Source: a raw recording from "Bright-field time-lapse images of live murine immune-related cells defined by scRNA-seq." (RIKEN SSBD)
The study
The depositors filmed single live mouse cells, then isolated them with an automated cell picker and profiled them by single-cell RNA sequencing, which gave each cell its type. One set covers three cell lines (T cell, leukemia, hematopoietic progenitor), apparently imaged as a mixture (inferred from the file name); another covers primary blood CD4+ T, CD8+ T and B cells.

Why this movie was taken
It is one recording of many in a collection pairing label-free movies with sequencing-based cell types; it was not chosen for a particular event. This cell was assigned to the hematopoietic progenitor line. No treatment or stimulus is recorded; medium, temperature and substrate are unknown. Single panel, greyscale transmitted light, 20x objective, one focal plane; brightness is optical contrast and depends on focus, not a reporter. 30 frames, 1 min apart, 0 to 29 min. The field is a 32 x 32 µm crop, enlarged 4x (0.08 µm per pixel as shown; original 0.32 µm), with fixed contrast and no frames dropped or averaged. The crop appears re-centred on the cell in each frame (inferred), so travel cannot be read and neighbours or debris may shift. Any other cell in view is of unknown type.

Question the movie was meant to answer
What do the shape, outline and internal texture of this cell look like over 29 min, and do they change?

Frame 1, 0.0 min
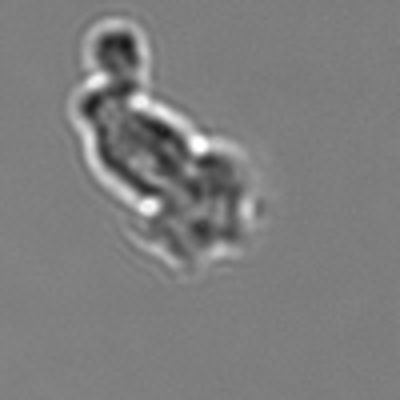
This is a single living mouse cell assigned to a hematopoietic progenitor line. Such cells carry a large nucleus within a thin rim of cytoplasm, and under the membrane lies an actin-myosin cortex that sets their shape. In other migrating leukocytes, actin polymerisation drives a thin front while the rear forms a knob-like uropod [PMC2808253]. With no stimulus recorded, the movie asks how this cell shapes itself unprompted, minute by minute, before sequencing gives its identity.

The cell is already strongly polarised rather than round, stretching about 20 µm along one axis. Its main body is about 8 µm wide and has a crisp, strongly refracting edge, as expected of thick, rounded cytoplasm, although focal height also sets that edge. At one end a neck pinches off a dense knob about 4 µm across, probably a uropod, though a bleb or a small attached cell or fragment would look similar. At the opposite end the cell widens into a lobed, irregular skirt with a faint edge, which suggests a thin, spread protrusion and probably the leading edge. Mottling inside the body could be nucleus, granules or vesicles, but without a label I cannot separate them. Together the shape suggests a crawling, amoeboid cell. The crop follows the cell, but the faint fixed texture of the background shifts behind it as it moves, so travel can test which end leads.

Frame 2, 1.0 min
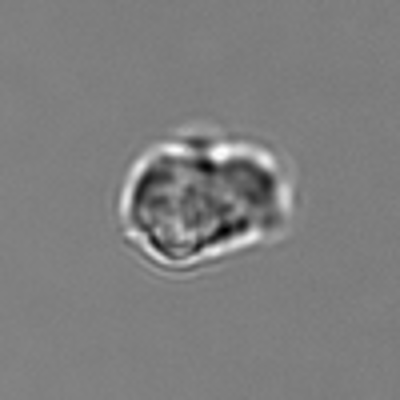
The cell has pulled in both ends and gathered into a compact, two-lobed body, shortening from about 20 to 13 µm within a minute. Meanwhile it moved forward about 3-4 µm against the fixed background, toward the side where the thin skirt lay and away from the knob. This fits the first reading: the skirt end led, and the knob was a rear that was drawn up. Actomyosin contraction of the cortex, with release of any attachment at the ends, is the probable cause. The knob and neck are gone and the irregular skirt no longer spreads. A fragment could also have detached unseen between frames.

A crisp, refracting edge now surrounds most of the cell, as expected if its cytoplasm has become thicker and rounder, or sits at a different height in the focal plane. A notch separates the larger, mottled lobe from a smaller one, probably a local cortical constriction or fold; it is not evidence of division. A faint cap outside the notch could be a thin protrusion, a bleb or what remains of the knob out of focus. With so large a jump in shape, continuity of cell identity rests on the tracking.

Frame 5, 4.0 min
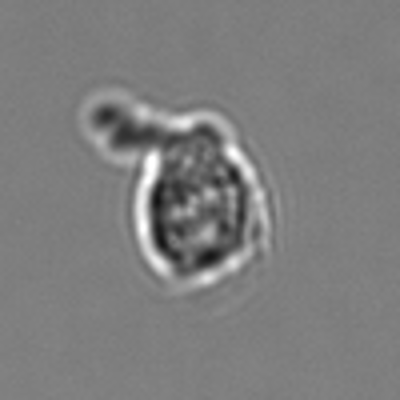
The cell leaves its compact state and travels, reshaping its whole outline each minute while a knob or arm trails behind it. By 2 min a smooth knob about 4 µm across bulges from one end while the opposite end tapers to a small tip. At 3 min a waist separates two lobes at one end, with a tiny tag at the other, and by 4 min a bent, two-lobed arm reaches about 6 µm from a plump, mottled body. Against the fixed background the cell advanced about 5, 7 and 12 µm in these three minutes, and each time the lobes lay almost directly behind.

A protrusion that stays at the back of a moving cell is probably a uropod, so these returning lobes support the 0 min reading. The tapered tip at 2 min and the tag at 3 min lie on the leading side and are more likely thin frontal processes than a rear. The lobes are rounded and lack the body's mottling, so bleb-like inflation may add to the uropod: in other cells, pressure from the contracting cortex inflates blebs over tens of seconds [PMC9337749]. Their blurred edge probably means they lift out of focus, unattached. One-minute sampling cannot show whether it is the same lobe throughout.

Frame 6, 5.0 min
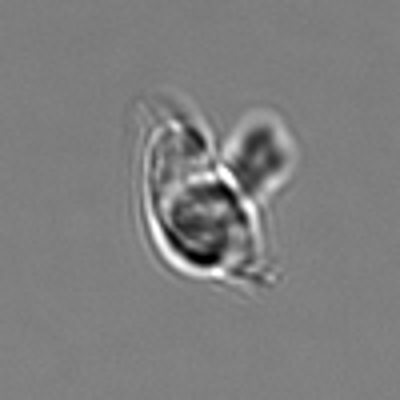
The cell trades its plump body for an elongated one about 17 µm long including a tip, having moved another 8 µm in nearly the same direction. One end is now a pale region with a fine, sharp edge, as expected of thinner cytoplasm near the focal plane. The other narrows to a slender tip about 4 µm long. The tip points roughly the way the cell has been moving, so it is more likely a leading process than a tail; the pale region lies behind. Because the whole outline covers no more area than at 4 min, about 120 µm², the cell has probably redistributed or tilted its cytoplasm and has not clearly spread against the substrate.

A rounded, mottled domain about 6 µm across stands out, bordered on one side by a bright arc. It may be the nucleus, or simply the thick part of the cell.

The bent arm is gone from its former place, and a blunt lobe about 5 µm wide now sits on the opposite flank, to the side of the path. The cell may have retracted one bleb and grown another, or swung its trailing arm across. The lobe stays blurred while the body's edge remains crisp across its base, supporting a lobe out of the body's focal plane; a loosely attached fragment remains possible.

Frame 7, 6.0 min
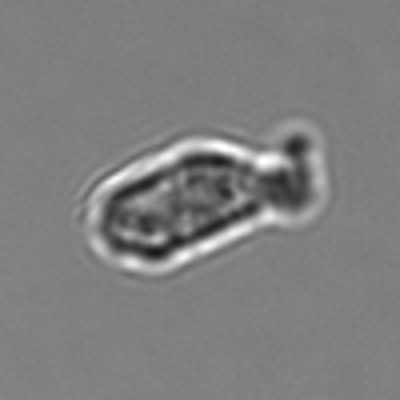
The cell turns by about 90° and drives forward some 11 µm, with the lobe now at its rear. It has drawn in the pale region and slender tip and re-formed a smooth-sided body about 14 µm long and 7 µm wide, aligned with the path. A strong refracting rim runs around nearly the whole body. The outline's area has hardly changed, so the cell has probably rearranged its cytoplasm into a column along its axis of travel; cortical contraction along the flanks is a likely cause, though nothing here reports it.

The body's long axis now lines up with the lobe instead of running past it. The lobe joins the body through a broad neck about 4 µm wide, without the crisp edge that crossed its base before, so its contents seem continuous with the body. This favours a true cell extension over a loose fragment. A small bud at its side fits bleb-like swelling there.

The shape recalls 0 min, and because the lobe lies directly behind the moving body, a uropod is the best reading. Mottling now spreads along the body, and the rounded domain is no longer distinct, leaving its identity as the nucleus unsettled.

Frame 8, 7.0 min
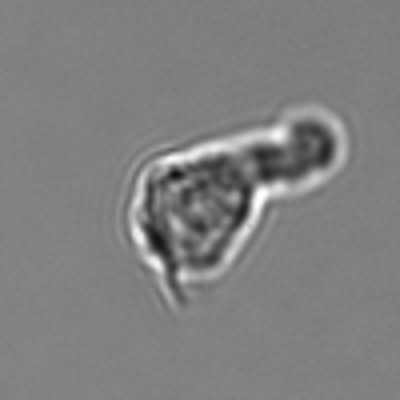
The cell keeps moving the same way, about 9 µm in this minute, and lengthens the lobe that trails it. The body shortens from about 14 to 9-10 µm and broadens to about 9 µm, as the stubby lobe becomes a round-tipped arm about 7 µm long pointing straight back along the path. The rear may have stayed attached and been drawn out as the body went on, or cortical contraction may have driven cytoplasm into it through the neck. The small side bud is no longer separate and may have merged into the tip. The lobe stays joined at the same end, further evidence that it belongs to the cell.

On the leading side, off to one flank, the cell now has a slender process about 3 µm long, continuous with a dense ridge along its flank. It resembles the tip at 5 min. Because it lies ahead of the body, a frontal spike or a thin sheet seen edge-on fits better than a retraction fibre left behind.

The arm's position strengthens the uropod reading. The body's texture has rearranged into finer mottling, without a clear nucleus.

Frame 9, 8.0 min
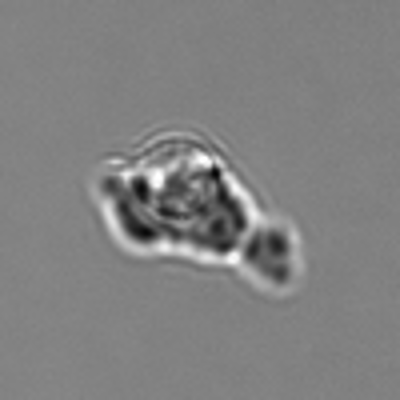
The cell swings onto a new course and covers about 15 µm in one minute, going the way its slender process pointed at 7 min. That process was therefore probably part of a new front, and not a tail under tension. The arm, which lay behind, is now a lobed knob about 5 µm long to one side of the path, as expected if the rear lags while the body turns. A narrow bright line sets the knob off from the body: perhaps a tight neck, though a fold or a change in focus could draw it, and it does not show that the knob has detached.

The slender process is gone, with only a small bud at the end opposite the knob. The arm has shifted by about 60° around the body, but the bud lies about 100° from where the process stood, so the cell did not simply swivel as a rigid whole; it remodelled as it turned.

The flank now behind the cell bulges into a pale, fine-edged cap about 6 µm wide, perhaps a shallow bleb or a thin sheet left over from an earlier front. Beside it, a rounded, mottled domain bordered by curved lines is distinct again and may be the nucleus.

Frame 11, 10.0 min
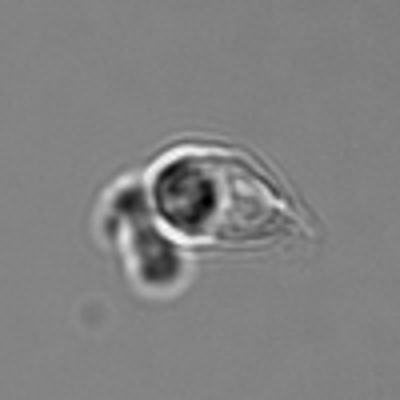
The cell first runs forward with its knob behind, then slows, turns and sorts its contents along a new axis. By 9 min it has moved about 14 µm; the pale cap has gone and a thick refracting rim encloses a body about 10 µm wide that tapers into the small trailing knob, without the bright line at its base. A fold or focus now explains that line better than a tight constriction.

By 10 min the cell has advanced only about 4 µm and its course has swung by about 120°. The half away from the lobes is now a pale, fine-edged wedge ending in a point on the leading side, probably a thin new front. The other half stays deep and holds a dense, rounded domain about 5 µm across, perhaps the nucleus or simply thicker cytoplasm. The outline as a whole covers slightly less area than at 9 min, so this is a redistribution of cytoplasm and not net spreading.

A bent, branched arm about 8 µm long lies at the new rear, blurred while the body's rim stays sharp, so it is probably raised and unattached. The trailing knob has either been carried around as the cell turned or been replaced by a new arm. The layout recalls 5 min.

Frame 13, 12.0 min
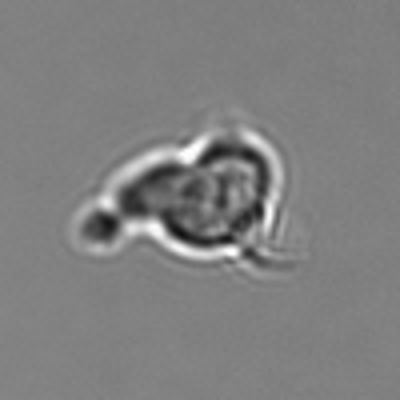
The cell moves steadily toward its thin end, about 8 then 9 µm, with the knob trailing. At 11 min the pointed wedge has widened into a fine-edged fan about 12 µm across on the leading side, so it is probably an actin-driven, adherent front. At the opposite end the branched arm shrinks to a knob about 3.5 µm across, probably withdrawn into the body, although part could have detached unseen. The outline's total area barely changes, about 95-105 µm² from 10 to 12 min, so the fan's growth was roughly matched by loss at the rear, as expected of a cell moving its cytoplasm forward.

By 12 min a strong refracting rim surrounds a waisted body, probably because the cytoplasm behind the front has been drawn up and deepened by cortical contraction. Only a thin, pale strand remains at one corner of the former fan. It still lies on the leading side, so it is more likely the remains of the front than a tail. The body tapers toward the knob, which lies almost directly behind the moving cell, supporting a uropod. The dense domain seen at 10 min has dispersed into mottling, suggesting that it partly reflected cytoplasmic depth.

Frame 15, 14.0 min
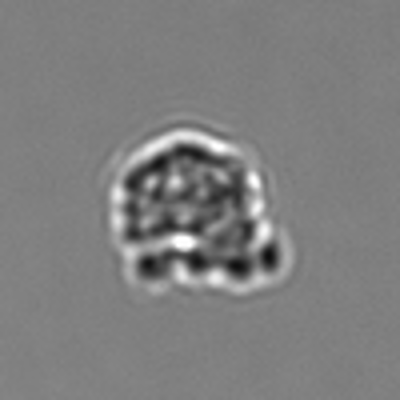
The cell keeps its polarity for a minute, then turns by about 100° and gathers its rear into a row of lobes. At 13 min, after a further 7 µm of travel, the trailing knob remains at the same end but has become two-beaded, while the leading side forms a smooth, strongly refracting arc. The former strand is gone, and a thin spike now rises from one end of the arc. A faint, blurred bead also appears beside one flank, probably out of focus.

By 14 min, after another 6 µm, spike and end knob are gone, and four dense, rounded lobes, each about 2 µm across, line one flank of a body about 12 by 9 µm. That flank is the new rear, directly opposite the smooth side that leads. A bright cleft separates part of the row from the body, while the rest appears joined to it. The beaded uropod may have lengthened and folded along the new rear, or cortical contraction may have driven several blebs there.

Coarser mottling and a broken, beaded rim fit a crumpled surface or crowded vesicles. Early apoptosis could also produce many blebs, but lobes confined to the trailing side of a cell that is still moving fit reorganisation of the rear better.

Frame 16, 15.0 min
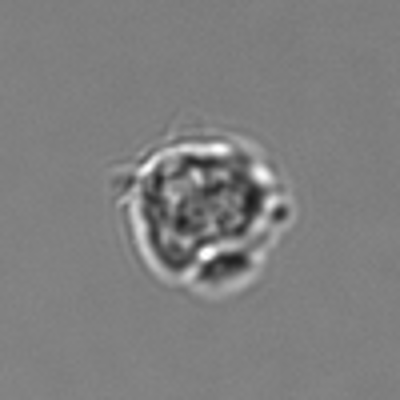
The cell almost stops, moving only about 2 µm, rounds up further and loses most of its row of lobes. The body is now about 11 µm across, and the four lobes have given way to one elongated lobe, about 4.5 by 2 µm, and a separate bead about 1 µm wide farther along the same flank. Lobes probably shrank and merged as cortex re-formed under their membrane and contracted, though a folded arm could have shortened, or fragments could have detached unseen. A bright cleft still borders the lobe, but a pale outline runs from it toward the bead, so both may belong to one thin fold or extension against the body.

On the side away from the bead, the cell now bears a short, thin spike about 2 µm long, perhaps a filopodium or the edge of a new thin sheet. So little movement makes front and rear hard to assign here, but the spike lies on the side toward which the cell is creeping.

The rim is smoother along much of the body and the mottling finer, as expected if the cortex has partly recovered. Fewer lobes weaken the apoptosis reading. No nucleus stands out.

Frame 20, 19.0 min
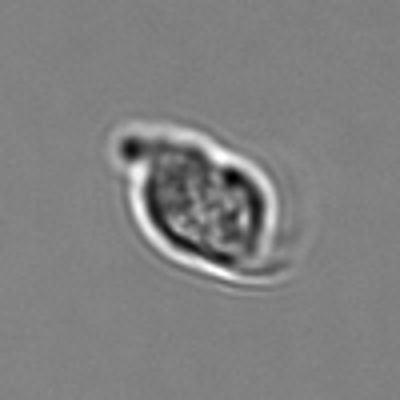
The cell recovers from its lobed, rounded state and sets off again, covering about 37 µm in four minutes on a course that curves through roughly 150°, which argues against early apoptosis. By 16 min its row of lobes has gone, leaving a smooth, angular body with one knob. At 17 min one end flattens into a pale, fine-edged skirt about 9 µm wide, pointing straight along the new path, so it is probably an adherent, actin-driven front. Here the cell does spread: its outline covers about a fifth more area than at 16 min. Mottled contents reach into the skirt's base, suggesting that it drew in cytoplasm and was not an empty bleb.

Within a minute the cell rounds to about 10 µm and its area falls back, probably by cortical contraction. Thin curved lines now run along one flank and past it, perhaps the skirt folded back or a lifted ruffle. By 19 min the cell is oval, with a faint-edged sheet and curved strand leading and a dense knob about 2 µm across at the rear.

A knob appears in all four frames, always on the trailing side while the axis turns with the path. This strongly supports a uropod, although one-minute gaps cannot prove it is the same knob.

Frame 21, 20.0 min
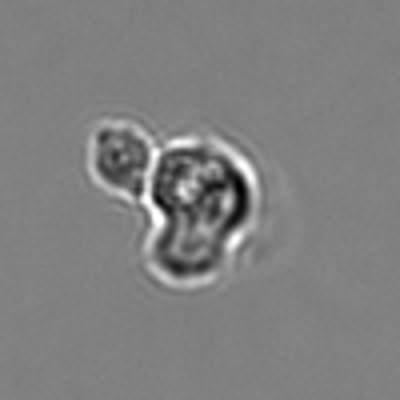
The cell travels another 9 µm behind its faint sheet while its rear swells and its flank bulges. The dense 2 µm knob is replaced at the same end by a roughly 5 µm lobe, still trailing, while a second lobe about 6 µm wide bulges sideways beyond a waist. Cortical pressure probably drove cytoplasm outward where the cortex was weak; other cells inflate blebs over tens of seconds [PMC9337749].

The trailing lobe holds mottled contents and a dense spot, so if it grew from the knob, it took in granular cytoplasm rather than only clear fluid. A bright line crosses its base, as at 8 min, and may mark a tight neck or fold. A separate small cell or fragment touching the body remains possible, and nothing here demonstrates division.

The faint-edged sheet lies directly ahead and the swollen lobe behind, so front-rear polarity survives the change of shape. Such swelling suggests a uropod that can take in cytoplasm, perhaps by blebbing, and not a knob of fixed size.

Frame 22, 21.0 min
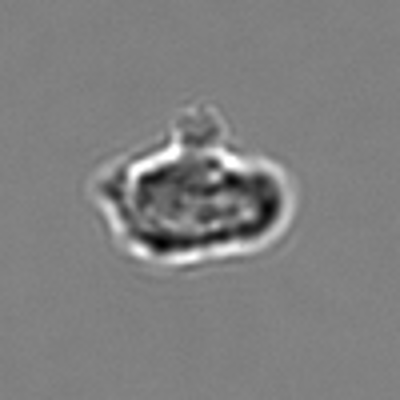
The cell nearly stalls, moving less than 2 µm, and draws its two-lobed shape back into one elongated body, about 14 by 9 µm, keeping only a smaller lobe on its long flank. The mottled 5 µm lobe has given way to a paler one, about 4 µm wide and 3 µm tall, so cortical contraction has probably returned cytoplasm to the body. Alternatively, the cell retracted that lobe and blebbed elsewhere, since the lobe's position around the body has shifted by roughly 60°; swivelling could also explain this.

The refracting rim now breaks at the lobe's base, leaving a gap about 2 µm wide where its contents seem to run into the body. If it is the same lobe, this favours a cytoplasm-filled extension over the separate cell or fragment allowed at 20 min.

The faint leading sheet is no longer visible. The end of the body that lay behind during the last advance bears a pointed flange outside a bright inner line, perhaps a fold or the start of a new rear extension. With the front withdrawn and travel paused, front and rear cannot be assigned in this frame.

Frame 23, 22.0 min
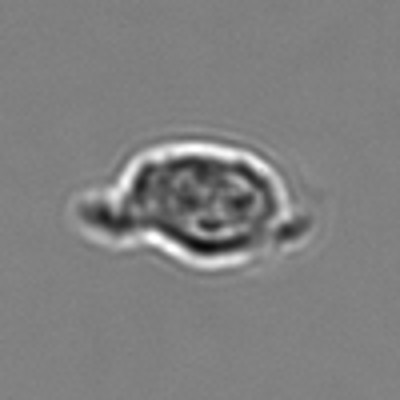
The cell starts off again, moving about 8 µm along the axis of its body, and extends at both ends, stretching to about 20 µm overall around a body roughly 13 by 10 µm. It has withdrawn its flank lobe: a smooth, unbroken refracting arc now covers the long flank where the lobe stood, so the cortex has probably closed over its base and contracted the contents back into the body. Such reversibility fits a bleb.

The trailing end bears a dense, blunt arm about 4-5 µm long, joined through a gap in the rim and perhaps grown from the pointed flange. The leading end has a smaller extension, about 3 µm long, with a pale break at its base. Travel therefore assigns the ends: the arm is probably a re-formed uropod, and the smaller extension a frontal pseudopod or bleb. The cell may instead have swivelled and carried the old lobe to the rear.

Curved bright lines border rounded domains inside the body, possibly vesicles or part of the nuclear outline, but the nucleus remains unresolved.

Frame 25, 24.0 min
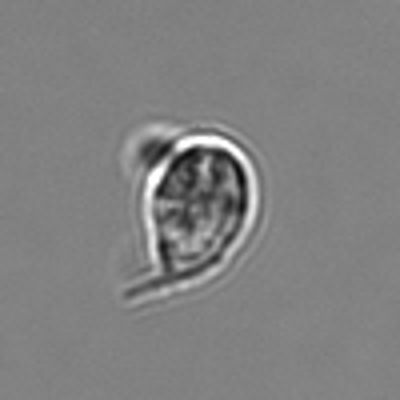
The cell moves fast, about 17 µm and then 9 µm, as it gathers into a compact teardrop about 11 by 9 µm and thinner processes replace its blunt extensions. At 23 min the body tapers backward into a neck with a roughly 2 µm knob, and the leading extension has thinned to a curved, forked strand, perhaps a ruffle edge. By 24 min the neck is gone and the refracting rim is strong all round, so cortical contraction has probably returned cytoplasm to the body. The blurred knob now sits against that unbroken rim, still behind the cell, as expected of a small uropod or bleb out of focus, although a detached fragment is possible.

The curved strand has vanished, and a straight process about 4 µm long leaves the body on the leading side, off to one flank, running into a ridge along it. This repeats the 7 min layout. Its position ahead of the body makes a thin sheet seen edge-on, or a spike, likelier than a retraction fibre pulled from a rear adhesion. Because knob and thin process have moved closer together around the body, rigid swivelling alone cannot explain the change. The mottling rearranges, still without a definite nucleus.

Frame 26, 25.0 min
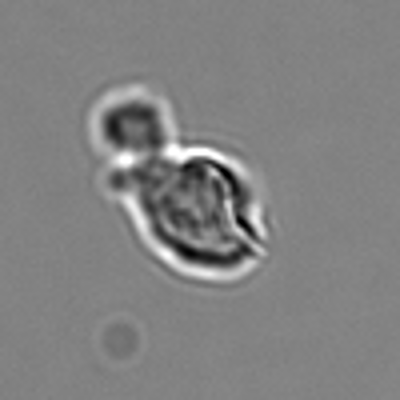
The cell re-extends along its axis of travel, moving about 11 µm while driving cytoplasm back into the trailing knob and reshaping its front. The blurred bud of 24 min is now a lobe about 4-5 µm across, directly behind the body, and the rim at its base has opened into a neck about 2-3 µm wide flanked by bright shoulders. Cortical contraction in the body probably pushed contents through a weak spot, though the rear could also have stayed attached and been drawn out. The visible junction makes the detached fragment allowed at 24 min less likely. A second bud, about 1.5 µm wide, beside the neck fits bleb-like swelling at the rear.

The body has lengthened to about 13 by 8 µm, and the straight process is gone. At the leading end a bright inner line now converges with the rim at a short point, probably a fold or thin sheet seen edge-on. The knob therefore lies behind and the thin process ahead, which supports a uropod that changes size while keeping its place in the moving cell. The nucleus remains unresolved within finer mottling.

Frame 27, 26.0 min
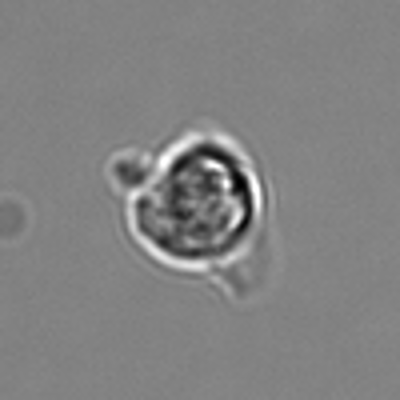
The cell surges forward about 16 µm and gathers its elongated body into a nearly round one, about 11 µm across, taking back most of the cytoplasm it had sent into the rear lobe. A refracting rim now surrounds almost all of it, as expected if cortical contraction has closed the wide neck. The 4-5 µm lobe is gone and a blurred knob about 2.5 µm across trails behind, either its shrunken remnant or the small neighbouring bud, enlarged while the lobe withdrew. The rim is faint at the knob's base, so a narrow connection may persist.

Ahead, the pointed flange has given way to a pale, faint-edged veil reaching about 3 µm beyond the rim, close to the direction of travel, so it is probably a thin actin-supported leading sheet. Advance of the front and retraction of the rear lobe in the same minute are what an amoeboid cycle of protrusion and rear contraction would produce.

The long inner line has shortened to bright arcs beneath the rim, consistent with a fold relaxing, but a nuclear border remains possible amid the coarser mottling.

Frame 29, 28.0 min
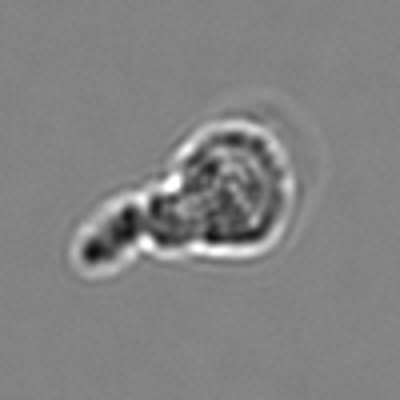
The cell rounds up and slows to about 6 µm in a minute, then re-extends along a single axis and covers about 17 µm in the next. At 27 min the cortex has probably contracted: a strong refracting rim encloses a body about 10 by 9 µm. The knob and veil of 26 min are no longer in place; a blurred, blunt lobe sits to the side of the path, near the veil's former site, beside a narrow, fine-edged sheet along the same flank. A bright ring beside the lobe's base could be a vesicle or a fold acting as a lens. Opposed ends are briefly lost, so the cell has remodelled or swivelled.

By 28 min the cell is nearly 20 µm long, with a dense arm about 6 µm long trailing and a very faint, rounded veil reaching about 3 µm beyond the rim on the leading side. Bright shoulders mark two waists, probably cortical constrictions squeezing cytoplasm along the rear. The veil is probably a thin actin-supported sheet. This recreates the 0 min layout of knob and thin skirt, with travel showing the arm as the rear: polarity can be lost for a minute and rebuilt. Curved lines inside the body may be folds or a nuclear border.

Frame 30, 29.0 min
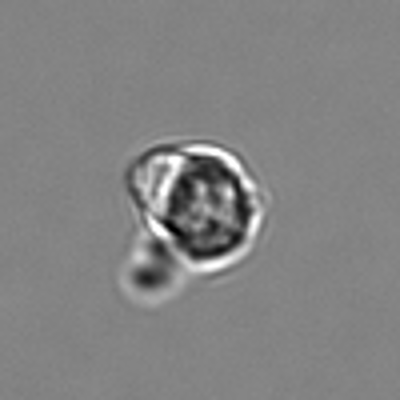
The cell ends the movie by collapsing its stretched shape again while moving about 6 µm, from nearly 20 µm to a compact body about 11 by 10 µm, probably through another cortical contraction that drew the arm's cytoplasm inward. What remains of the arm is probably the blurred knob with a smaller bead at its base, still on the trailing side. The body's rim stays sharp across that base, so the knob probably lies out of focus on a thin neck, although a detached fragment is possible.

The faint leading veil has gone. A cap about 5 µm wide now bulges beside the knob, also toward the rear, with a dark edge and bright inner line, unlike the rest of the rim. It may be a shallow bleb or folded sheet at another height.

Over 29 min the cell repeatedly gathers and re-extends without revealing a definite nucleus, yet it migrates throughout: its path is about 260 µm, with a net displacement of about 127 µm, and the knob lies behind it in most frames. This is a motile, polarised cell that often turns. Nothing recorded here shows a guiding cue, so directed migration is not established.

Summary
This hematopoietic progenitor-line cell crawls or glides through the whole movie as a polarised amoeboid cell. The crop follows it, but the fixed background texture shows how far it went: a path of about 260 µm and a net displacement of about 127 µm in 29 min, averaging 8.7 µm/min. Cytotoxic T cells in collagen averaged about 5 µm/min [PMC7028084]. A knob or arm trails and thin processes usually lead, as with the uropod and actin-rich front of other migrating leukocytes [PMC2808253]. Contraction and actin assembly are inferred; neither was labelled.

The cell began about 20 µm long, with a knob opposite a thin skirt (0 min), then shortened to about 13 µm by 1 min. It turned at 5 to 6 min, trailing an arm that reached 7 µm at 7 min, and turned again at 8 and 10 min. It advanced behind a 12 µm fan at 11 min, folded its rear into lobes as it turned at 14 min, and nearly stopped at 15 min. A true spread front appeared at 17 min. After another pause at 21 min it ran steadily to the end, alternating stretched (22, 25, 28 min) and compact (24, 27, 29 min) shapes.

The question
Shape and outline clearly change: the cell is elongated at 0, 6, 22 and 28 min, and compact at 1, 15, 27 and 29 min. Its edge alternates between a strong refracting rim and the faint margins of thin sheets (0, 11, 17 min). The rim is not a pure measure of thickness, because two nearly round cells of the same line differ greatly in it, so focal height also matters. Texture changes from coarse mottling at 14 min to finer mottling at 15 min, but depth and focus contribute, and the nucleus stays unresolved. One-minute gaps hide how lobes form. Two other progenitor-line cells stayed nearly round, so this behaviour does not typify every cell of the line.

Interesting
1. The knob is probably a uropod. It lay on the trailing side (more than 120° from the direction of travel) in 24 of 28 frames from 2 to 29 min; the exceptions (5, 8, 21, 27 min) fall at turns, slowing or a near-stall. Thin processes mostly lay ahead. Confidence is high for front-rear order, moderate for uropod identity. A leukemia-line cell kept a similar knob throughout, but here size and form vary, so one persistent structure is not proven. One nearly round cell in the set moved almost straight at 6 µm/min, perhaps drifting, so passive drift may add to the speed; the order survives subtracting a constant drift. Uropod and F-actin markers would test it.

2. The rear lobe swells and shrinks within a minute (about 2 µm at 19 min, 5 µm at 20 min; 4-5 µm at 25 min, 2.5 µm at 26 min), and its neck can look crossed by an edge (20 min) or open (25 min). This fits cytoplasm exchange with the body, perhaps by blebbing. Confidence is moderate for exchange, low for mechanism. Membrane and cortex markers, blebbistatin and Arp2/3 inhibition would separate the causes.

3. Slender tips and spikes (5, 7, 15, 24 min) lie on the leading side, so they are probably frontal spikes or sheets seen edge-on and not retraction fibres. Only the 17 min skirt clearly raised the cell's footprint, by about a fifth; the 11 min fan was balanced by loss at the rear. Confidence is moderate for position, low for structure. Interference reflection microscopy and z-stacks would show which parts adhere.

